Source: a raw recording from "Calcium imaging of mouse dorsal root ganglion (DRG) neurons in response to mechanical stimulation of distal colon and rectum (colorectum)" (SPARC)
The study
Colorectum, spinal nerves and DRGs (T12 to S1) were kept connected ex vivo in 32–34°C Krebs solution. The collection was made to characterise how colorectal afferents respond to chemical stimuli (acidic hypertonic solution, inflammatory soup) and in which ganglia they lie; mechanical stimuli (distension, mucosal shear) were given first.

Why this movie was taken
It is one recording of many, not chosen for what it shows, and may be uneventful. L1 DRG of a female mouse, 29.9 weeks, saline group. Judging by the file name, the stimulus is probably graded colorectal distension (15 to 60 mmHg steps); onset times are not recorded. VGLUT2 sensory neurons express GCaMP6f (brighter when calcium rises); only a small share of them serve the colon. Widefield. Top: fluorescence as deposited, reduced in size. Bottom: same field, aligned, each spot's rise over baseline relative to its surroundings (black none, white 4%), lightly smoothed in space and time; it hides field-wide changes, and focus shifts, movement or debris can light it up. Rings or crescents there during shifts are probably dust. One contrast throughout. 175 frames, one in 12 of 2100, so brief events can be missed. No time stamps (complete recordings in this series last about 30–35 s); scale unknown.

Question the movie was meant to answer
Do any neurons in this ganglion change their calcium signal during the recording, and if so, which and when?

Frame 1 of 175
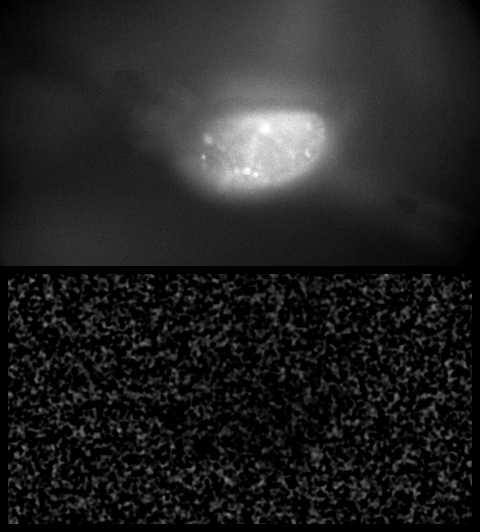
The L1 dorsal root ganglion houses the cell bodies of sensory neurons whose single axon splits, one branch running out to the periphery and the other into the spinal cord. It appears as a bright oval packed with VGLUT2-lineage neurons expressing GCaMP6f, with faint strands leaving both ends that are probably the spinal nerve and dorsal root. In colorectal afferents, stretch of the gut wall opens mechanosensitive channels at the endings. Spikes then travel to the ganglion and can invade the soma, where voltage-gated calcium channels let calcium in and GCaMP6f brightens. Calcium is cleared more slowly than a spike lasts, so trains of spikes sum into a longer glow. Distension, the probable stimulus here, should therefore pick out only the few L1 neurons that serve the colon.

At this moment the ganglion shows no detectable response. A handful of somata or small clusters outshine the hazy mass, but the rise-over-baseline map holds only fine-grained noise, with none of them standing out. Their brightness could reflect high GCaMP6f expression, raised resting calcium, damaged cells or autofluorescence, and one frame cannot separate these. Brightness alone does not mark them as colonic afferents; only a change over time could suggest that.

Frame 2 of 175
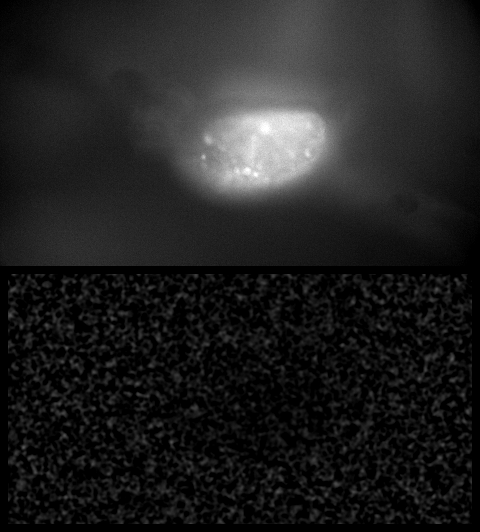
The ganglion's neurons stay quiet across this first interval, roughly a fifth of a second if the recording has the usual length. The bright somata keep the same places and relative brightness, and no cell-sized spot rises above its surroundings in the change map. The grain there is dimmer than before, both over the ganglion and over the empty bath, so it is noise being averaged down rather than calcium falling in neurons.

That interval would be long enough to catch a strong spike train starting, because GCaMP6f brightens within tens to hundreds of milliseconds of calcium entry. The silence suggests that any colonic afferents here are not firing hard enough to raise somatic calcium detectably, probably because the gut wall is not yet being stretched, though the onset is unrecorded. In a similar ex vivo preparation even one spike usually brightens a soma by more than 3% and takes 1–2 s to fade (PMC6513768), so a spike in a sharply focused soma would probably show. Activity in somata deep in the haze could still go unseen.

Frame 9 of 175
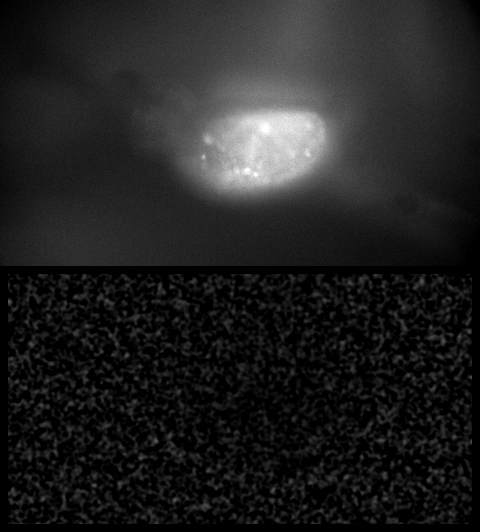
The ganglion's neurons remain at rest for another second or so: no soma brightens, and the change map over the ganglion never gathers into a cell-sized spot that lasts from one frame to the next. The noise is weakest over the ganglion, where the fluorescence is strongest, so a rise of about two percent in a sharply focused soma should have shown there, although one of a percent would be close to the noise.

The bright somata also hold steady, which argues against their being cells that fire in repeated bursts, since calcium would then climb and decay over this time. High GCaMP6f expression, autofluorescence or a stable high calcium level in damaged cells all still fit. Sensory neurons generally fire little unless their endings are stimulated, so this silence is what an undisturbed ganglion would show. It probably serves as a pre-stimulus baseline, although a weak stretch below the afferents' threshold would look the same.

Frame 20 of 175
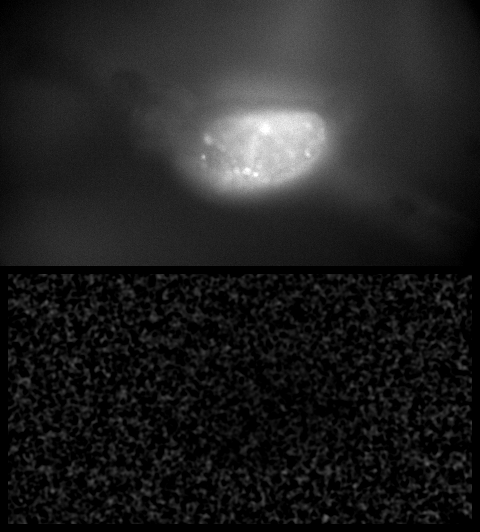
The ganglion's neurons stay at rest for roughly two more seconds. No soma brightens beyond the flicker between frames, and the change map over the ganglion still holds only shifting grain, with no cell-sized spot that persists.

Travel time cannot easily explain this silence. Even slow unmyelinated afferents, which conduct at around half a metre to a metre per second in other preparations, would carry spikes over the few centimetres from colon to ganglion in about a tenth of a second. If the gut wall had already been stretched enough to drive a superficial L1 afferent hard, its somatic calcium should have begun to rise by now. Either the stretch has probably not started, or it is too weak for the afferents in view. It is also possible that few or none of the visible somata serve the colon, and the frames so far cannot separate these.

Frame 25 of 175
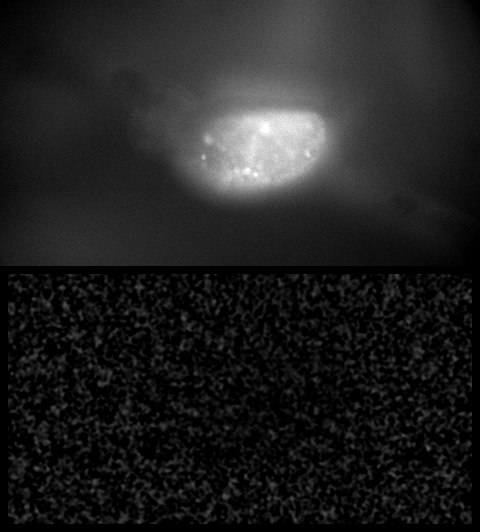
The ganglion's neurons stay quiet for about another second, bringing the silence to some four or five seconds from the start. No soma brightens or fades in a way that lasts, and over the ganglion the change map shows only weak grain that rearranges from frame to frame.

This silence also counts against slow, steady firing in the sharply focused somata. In a similar ex vivo preparation GCaMP6f follows spikes one by one at up to about 4 Hz, so a slowly firing soma would ripple (PMC6513768). At higher rates the responses merge, and a neuron already discharging steadily could hold its calcium at a plateau, where entry with each spike balances pumping and buffering, and look as flat as a silent one. What the frames argue against is a neuron in focus changing its firing, so there is still no sign of a response to distension.

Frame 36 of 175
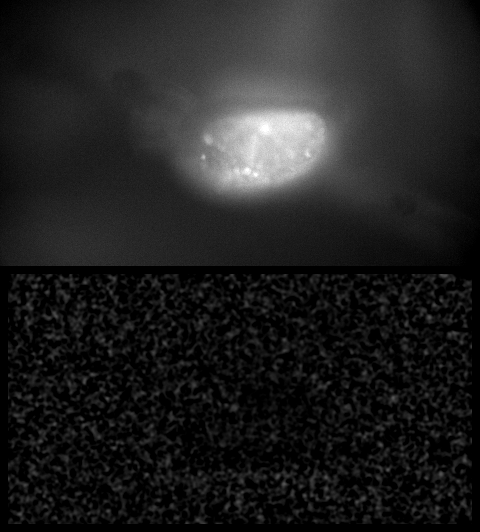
The ganglion's neurons stay at rest for about two more seconds, so the silence now covers roughly the first six to seven seconds of the recording. No soma brightens or fades beyond the flicker. The change map stays weakest over the ganglion and forms no cell-sized spot that carries over from one frame to the next, so the grain does not report calcium entry.

If a pressure step has already begun, this length of silence would count against strongly driven low-threshold colonic afferents among the superficial somata. In other mouse preparations, many stretch-sensitive colonic afferents begin firing at or below about 15 mmHg, the presumed first step, and keep discharging while the stretch is held. High-threshold afferents could still be waiting for a higher pressure. With the onset unrecorded, a colon not yet distended remains the simpler guess.

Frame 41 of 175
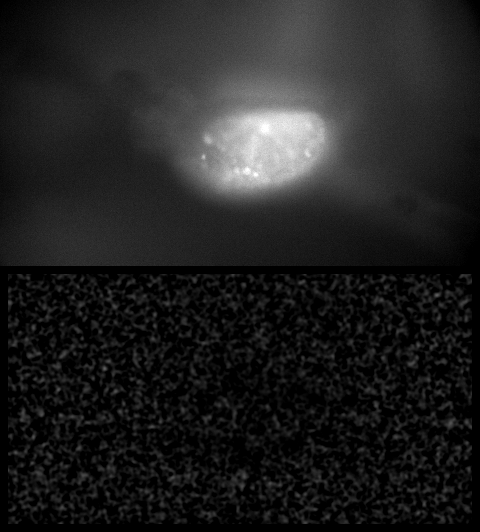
The ganglion's neurons stay at rest for about another second. No soma brightens beyond the flicker, and the change map over the ganglion forms no cell-sized spot that lasts. The strongest grain lies outside the ganglion, over dim bath and tissue, where there is little GCaMP6f signal to report calcium.

The quiet also says something about the many L1 neurons that do not serve the colon. Most normally supply skin, muscle or other viscera, and the dissection has probably cut their peripheral axons. In other preparations, injured sensory neurons can fire spontaneously in bursts, which would make somatic calcium rise and fall without any distension. No sharply focused soma does so here, so any later rise confined to a few cells would stand out from a quiet background. Activity in blurred or deeper somata, or spikes that fail where the axon branches and never invade the soma, would still be missed.

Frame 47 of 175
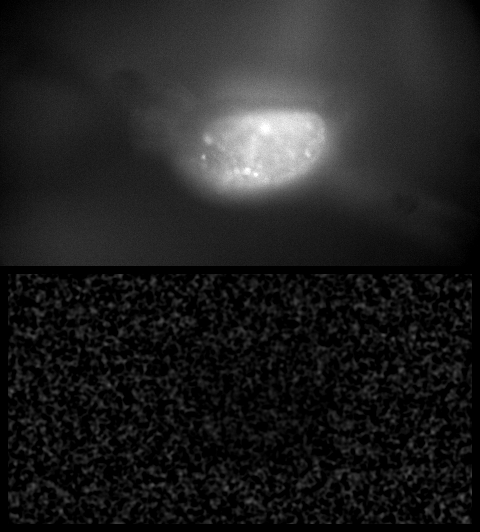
The ganglion's neurons stay at rest for about another second, bringing the silence to some eight or nine seconds. No soma brightens for longer than the flicker, and the change map over the ganglion holds only faint, rearranging grain.

L1's place in the colon's nerve supply makes a sparse response likely even once stretch begins. In other mouse studies, colonic afferents reach the cord by two routes: the splanchnic nerves to thoracolumbar ganglia, including L1, and the pelvic nerve to L6 and S1. Many stretch-sensitive endings belong to the pelvic route, while splanchnic endings lie more in the serosa and mesentery and often need stronger stimuli (PMC6288476). Region matters too: removing T13–L1 ganglia reduces pain responses to distal colonic distension from about 40 mmHg upward but leaves responses to rectal distension unchanged (PMC9475039). A silent L1 ganglion could therefore accompany a mild distension that excites sacral ganglia, though these frames cannot show whether the colon is distended.

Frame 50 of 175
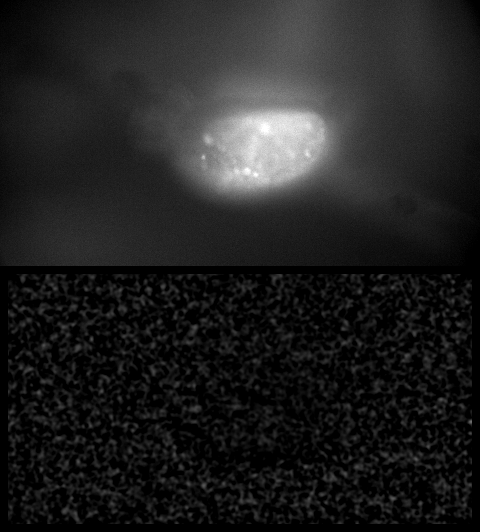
The ganglion's neurons show no clear response over this half second or so, though one place is worth following. A faint patch appears in the change map at the ganglion's edge, just outside the bright soma at one end, and is still there, slightly weaker, in the current frame. It amounts to about a percent, and the soma itself does not visibly brighten.

A soma starting to fire could begin this way, but its calcium should keep climbing while spikes arrive, or decay smoothly once they stop. In a similar preparation even one spike usually gives more than 3% (PMC6513768). The patch lies where the tissue is dimmer and brightness falls steeply, so chance noise of this size is common, and the ganglion also shifts by a small fraction of a cell's width as the patch peaks. Noise, perhaps helped by that shift, is the likelier cause. Because nerves still link the colon to the ganglion, a gut wall beginning to stretch might tug on it, but bath flow could do the same, so this does not mark stimulus onset.

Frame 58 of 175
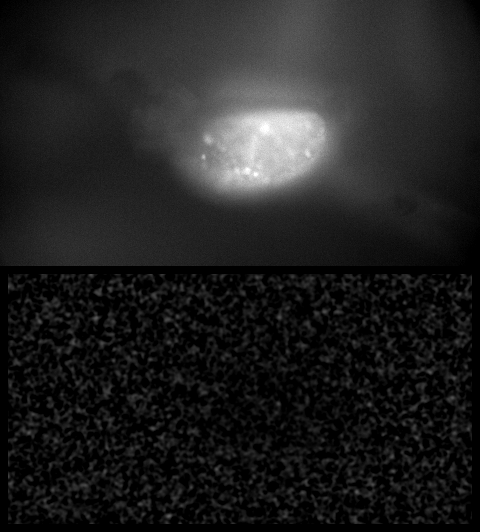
The neurons remain at rest for about another 1.5 seconds, and the faint patch at the ganglion's edge has gone without becoming a response. It drops back into the grain almost at once, and the bright soma beside it neither brightens nor dims. A sensory soma that had taken in calcium during a spike train would probably glow for longer. In other preparations, its large volume, together with buffering, pumping and mitochondrial uptake, usually stretches recovery over a second or more. So quick a loss, with no climb first, supports the earlier reading of a small shift or noise rather than firing.

No other soma holds a rise from frame to frame, so about ten seconds in, the superficial neurons show no sign of recruitment. If the ganglion was tugged slightly, that did not visibly excite its cells, although a weak or deep response could still be hidden.

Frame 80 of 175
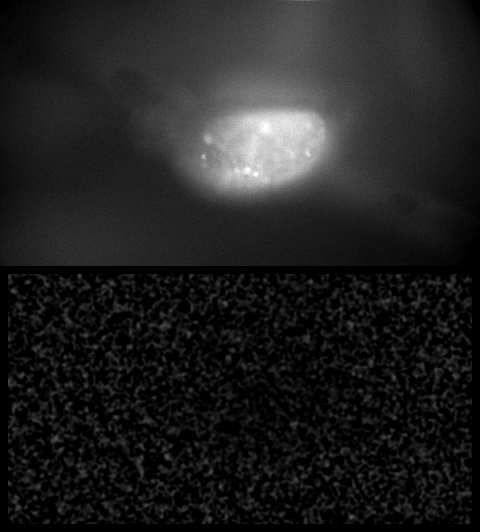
The ganglion's neurons stay at rest for about four more seconds, so the silence now reaches some 14 to 16 seconds, nearly half the recording. No soma brightens beyond the flicker, and the grain over the ganglion remains weak and keeps rearranging.

This longer stretch also argues against strong short bursts. Some stretch-sensitive afferents in other preparations fire mainly while pressure is rising and then adapt. A vigorous burst should still leave a fading glow in the soma across several of these frames, since recovery takes 1–2 s in a similar preparation (PMC6513768), and none appears. Nor does the ganglion brighten as a whole in the direct fluorescence, so there is no sign of a large shared depolarisation that the change map would hide. Either the colon is still unstretched, or its superficial L1 afferents are too few or too weakly driven to show.

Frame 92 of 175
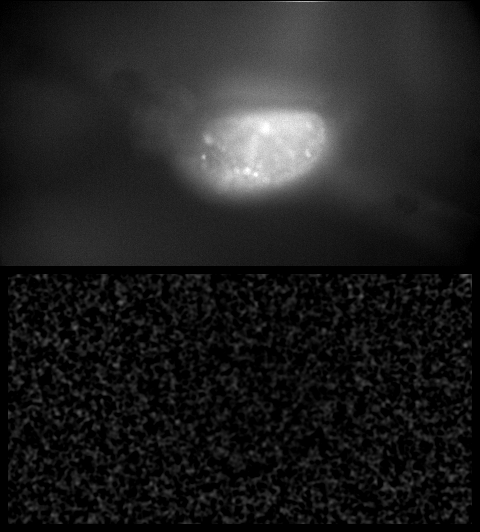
The ganglion's neurons stay at rest for about two more seconds, so the silence now passes the halfway point, at roughly 16 to 18 seconds. No soma brightens beyond the flicker, and the change map over the ganglion holds only weak grain that rearranges from frame to frame.

The bright somata also show no slow upward creep since the start; with the ganglion around them they have dimmed by about half a percent, as the surroundings have too, which suggests bleaching or the lamp. The very brightest is clipped in the direct view, so a small rise there could hide. Cells failing under dissection or poor oxygenation would probably lose control of calcium as pumps fell behind leak, and drift brighter over time. The others' steadiness suggests that calcium entry and removal are balanced, at least over these seconds, although cells damaged earlier and already loaded with calcium, or somata bright from autofluorescence, would look just as flat. The silence does not prove the neurons can respond, because no visible cell has yet given a rise that would serve as a positive control.

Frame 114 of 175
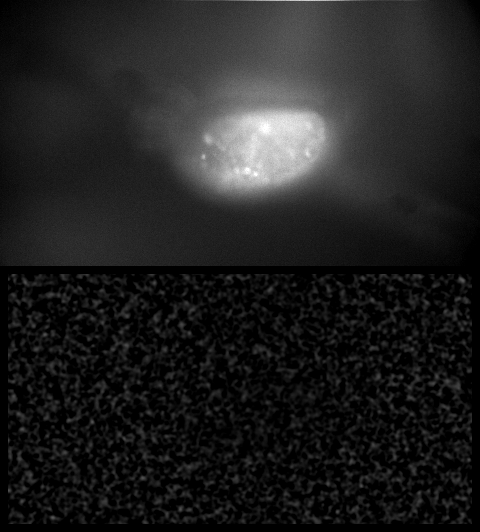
The ganglion's neurons stay at rest for about four more seconds, so the silence now covers some 20 to 23 seconds, close to two-thirds of the recording. No soma brightens beyond the flicker. A faint streak in the change map along the ganglion's upper margin is no stronger than the surrounding grain and follows the steep edge in brightness, so it is more likely a tiny shift than calcium entry.

If pressure has been rising in steps, this silence would also begin to count against high-threshold afferents among the superficial somata, but the frames cannot show that any step was delivered. Some colonic afferents may be unable to answer stretch at all. In other mouse studies, a share of them are mechanically silent until inflammatory mediators sensitise their endings. The saline group is probably the untreated comparison, so such cells could be present here and remain quiet whatever the pressure.

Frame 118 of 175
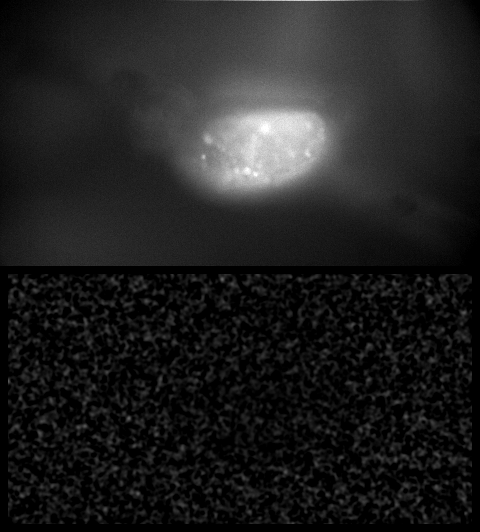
The ganglion's neurons stay at rest for somewhat under another second. No soma brightens beyond the flicker, and the faint streak along the upper margin has dissolved into the grain, as a tiny shift or noise would and as a soma still recovering from a spike train probably would not.

Neighbouring neurons show no shared activity either. The row of bright somata near the lower margin keeps its brightness, with no joint rise. In other mouse studies, adjacent sensory neurons can fire together when the satellite glia wrapped around them become more strongly coupled through gap junctions, mainly after inflammation or nerve injury. The absence of such paired rises fits a ganglion from a saline animal, but with no cell visibly firing there was nothing to spread, so the frames do not test that coupling.

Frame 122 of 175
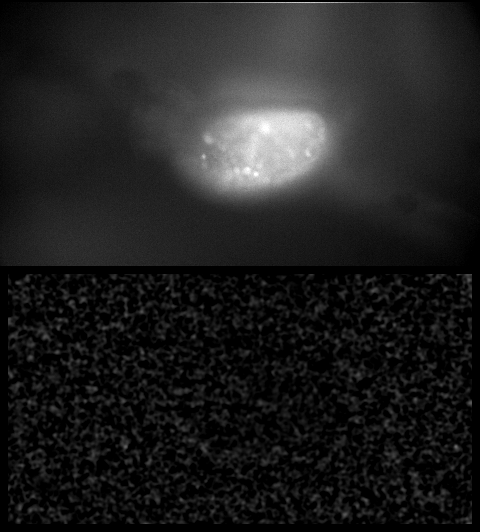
The ganglion's neurons stay at rest for somewhat under another second, bringing the silence to roughly 21 to 24 seconds. No soma brightens beyond the flicker. Faint streaks appear abruptly across the ganglion and along its lower margin in the current frame's change map, just as the whole field steps by a small fraction of a cell's width. They span more than a single soma and are no stronger than the grain outside it, so that shift explains them better than calcium entry.

How much this silence excludes depends on the type of neuron. In other preparations, many small C-type somata fire broad spikes with a strong calcium component, whereas large, fast-conducting somata fire narrow spikes that admit less calcium each. Colonic afferents are mostly C and thin Aδ fibres, so a superficial one firing hard should be among the easier cells to detect. The absence of any rise therefore still points to little or no strong drive reaching the visible cells, whether or not the colon is stretched.

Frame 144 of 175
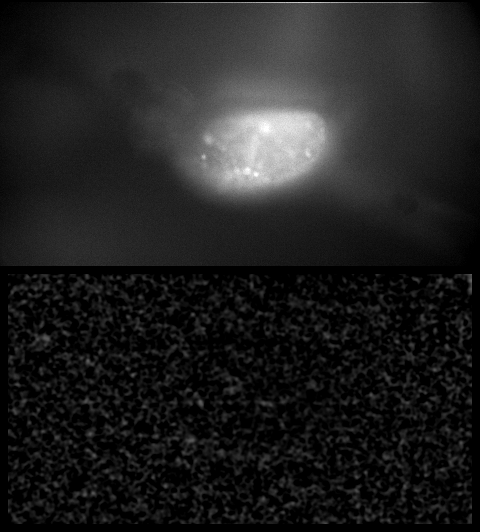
The ganglion's neurons show no clear response over about four more seconds, so the silence now reaches some 25 to 29 seconds. No soma holds a rise beyond the flicker. A faint glow in the change map persists all through this stretch at the ganglion's margin, including where one of the nerve strands joins it, with matching streaks inside the ganglion. It amounts to about half a percent.

Axons entering there could in principle take up calcium as spikes pass, but thin axons hold little GCaMP6f, and a volley strong enough to show in them should probably light some somata too. The glow began with the small step of the whole field and has lasted as long as the tissue has stayed displaced. It traces steep edges in brightness, and patches out in the dim surroundings belong to the same pattern. A shift therefore fits better than calcium, and the glow does not identify a colonic afferent or mark stimulus onset.

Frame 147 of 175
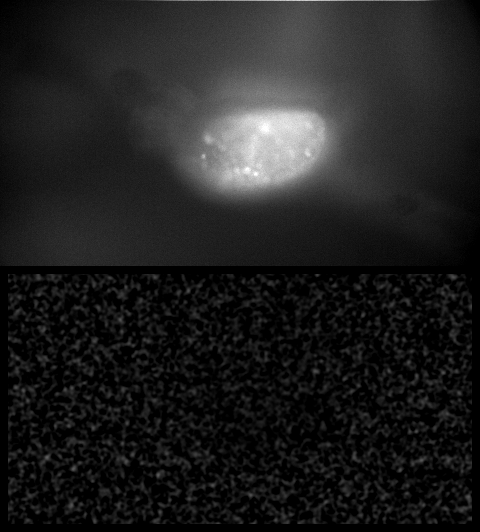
The ganglion's neurons stay at rest for about another half second. The faint glow at the margin, near where a nerve strand joins, drops back into the grain as the whole field steps again, with no soma brightening beside it or after it. The streaks inside the ganglion and the patches in the dim surroundings fade with it, so this loss is not peculiar to neural tissue.

The fading alone would not exclude axons. Thin fibres have much membrane for their volume, so their pumps can clear calcium faster than a soma's, and GCaMP6f itself dims within a few hundred milliseconds in other neurons. The stronger arguments are that the glow came and went with two steps of the field, and that no soma followed: spikes arriving from the periphery usually invade at least some cell bodies, where calcium would linger. A shift is therefore the better reading, and there is still no sign of a recruited afferent.

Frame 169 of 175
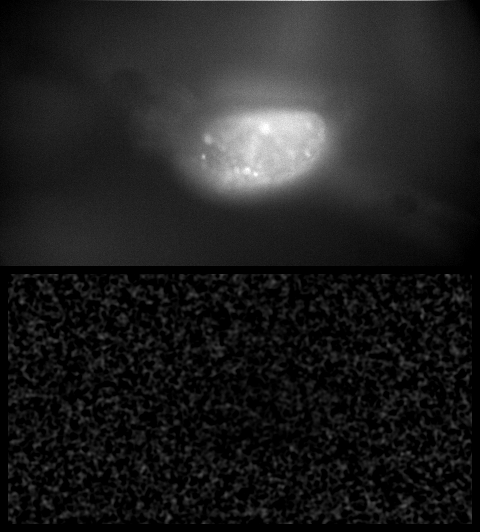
The ganglion's neurons stay at rest for about four more seconds, so the silence now reaches almost the end of the recording, some 29 to 34 seconds in. No soma holds a rise or a fall beyond the flicker, and the faint glow near the nerve strand does not return.

So far, then, no neuron in view can be named as responding. That need not mean the colon's afferents were silent. Colonic neurons make up less than a tenth of the cells even in L6, the richest ganglion (PMC6513768), and probably fewer here. Widefield imaging is sharp only for somata near one focal plane, which is why a similar study imaged each curved ganglion at several depths 50 µm apart (PMC6513768). Perhaps only a few colonic neurons, or none, were in focus. Without a recorded stimulus or a responding cell, unstretched gut, failed drive and unseen responders remain equally open.

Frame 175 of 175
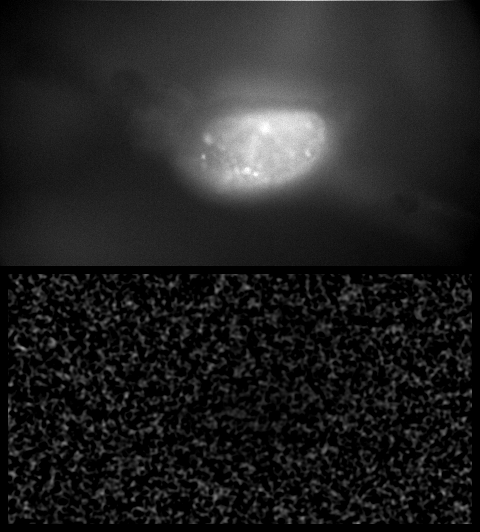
The ganglion's neurons end the recording at rest, with no soma brightening over this last second or so. Across the whole recording the ganglion has dimmed by about 2%, but the somata dim with it and the dark surroundings fade as well, so this is probably bleaching or the lamp rather than falling calcium. The grain in the change map grows stronger in the final frame, but it does so over the empty bath as well as the ganglion, as in the first frame, probably because fewer frames can be averaged at either end of the recording. It does not report a late calcium rise.

The answer to the movie's question is therefore that no neuron in view shows a detectable change in calcium, within the limits of sampling one frame in twelve. The simplest biological reading is that the visible superficial L1 somata received no strong spike drive, as expected if few of them serve the colon or if it was not stretched enough. Whether they could have responded remains untested: a depolarising stimulus such as high potassium, or electrical stimulation of the nerve, would show whether these somata can still report calcium entry.

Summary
Sensory neurons in the L1 ganglion send one axon branch to the periphery and one to the spinal cord. In colonic afferents, stretch opens channels at endings in the gut wall. Spikes that invade the soma let in calcium, and GCaMP6f brightens. In a similar ex vivo preparation, one spike usually adds more than 3% to a soma's fluorescence and fades over 1–2 s (PMC6513768).

No such glow appeared over the recording, about 30–35 s if it has the usual length. The bright somata present at the start kept their places and relative brightness to the end, while the whole ganglion dimmed by about 2% as the surroundings faded too, probably from bleaching or the lamp. A faint patch at the ganglion's edge near 8–10 s (frames 49–50) was within the noise expected there and soon gone. A glow along the margin and near a nerve strand at about 21–29 s (frames 122–146) switched on and off with two small steps of the whole field, and no soma followed. The neurons in focus were therefore either silent or firing too weakly, or too fast and steadily, to change their signal. Whether the colon was stretched is unknown.

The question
No neuron in view shows a detectable calcium change, so I can name no responder and no onset time. The movie answers the question partly. For rises of about 2% or more lasting a second in sharply focused somata the answer is a fairly clear no: frames 1, 36, 58, 92 and 169 show the same bright somata, while the change map holds only grain over the ganglion. That would probably include single spikes, if these neurons respond like those in L6. Frames 49–50 and 122–146 contain the only candidates, and neither behaves like a soma taking in calcium. The movie cannot exclude rises near 1%, very brief events between sampled frames, neurons outside the focal plane or a shared ganglion-wide change too small to see directly. Nor does it show that L1 colonic afferents ignore distension, because neither stimulus delivery nor cell responsiveness is confirmed.

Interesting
1. A few somata, including a row near one margin, stay much brighter than their neighbours. They could express more GCaMP6f, hold high resting calcium, be damaged or autofluoresce. I am sure they do not visibly respond, but not why they are bright, and the brightest is clipped in the direct view. Excitation at GCaMP's calcium-insensitive wavelength, a viability dye and a high-potassium challenge would help separate these.

2. No focused soma shows spontaneous bursts, although dissection probably cut many peripheral axons. This could mean that injury discharge is absent this soon after cutting, or has already subsided. I am fairly sure that bursts are absent in the somata in focus, but steady firing above about 4 Hz could pass as a plateau. Longer full-rate imaging with nerve recording, early and late after dissection, would test it.

3. The glow near the nerve strand could report calcium in axons, but I think this unlikely, since it came and went with shifts of the field, no soma followed and similar patches appeared outside the ganglion. Stimulating the nerve with and without tetrodotoxin, beside a calcium-insensitive marker to track movement, could separate the two, though some nociceptor sodium channels resist tetrodotoxin.

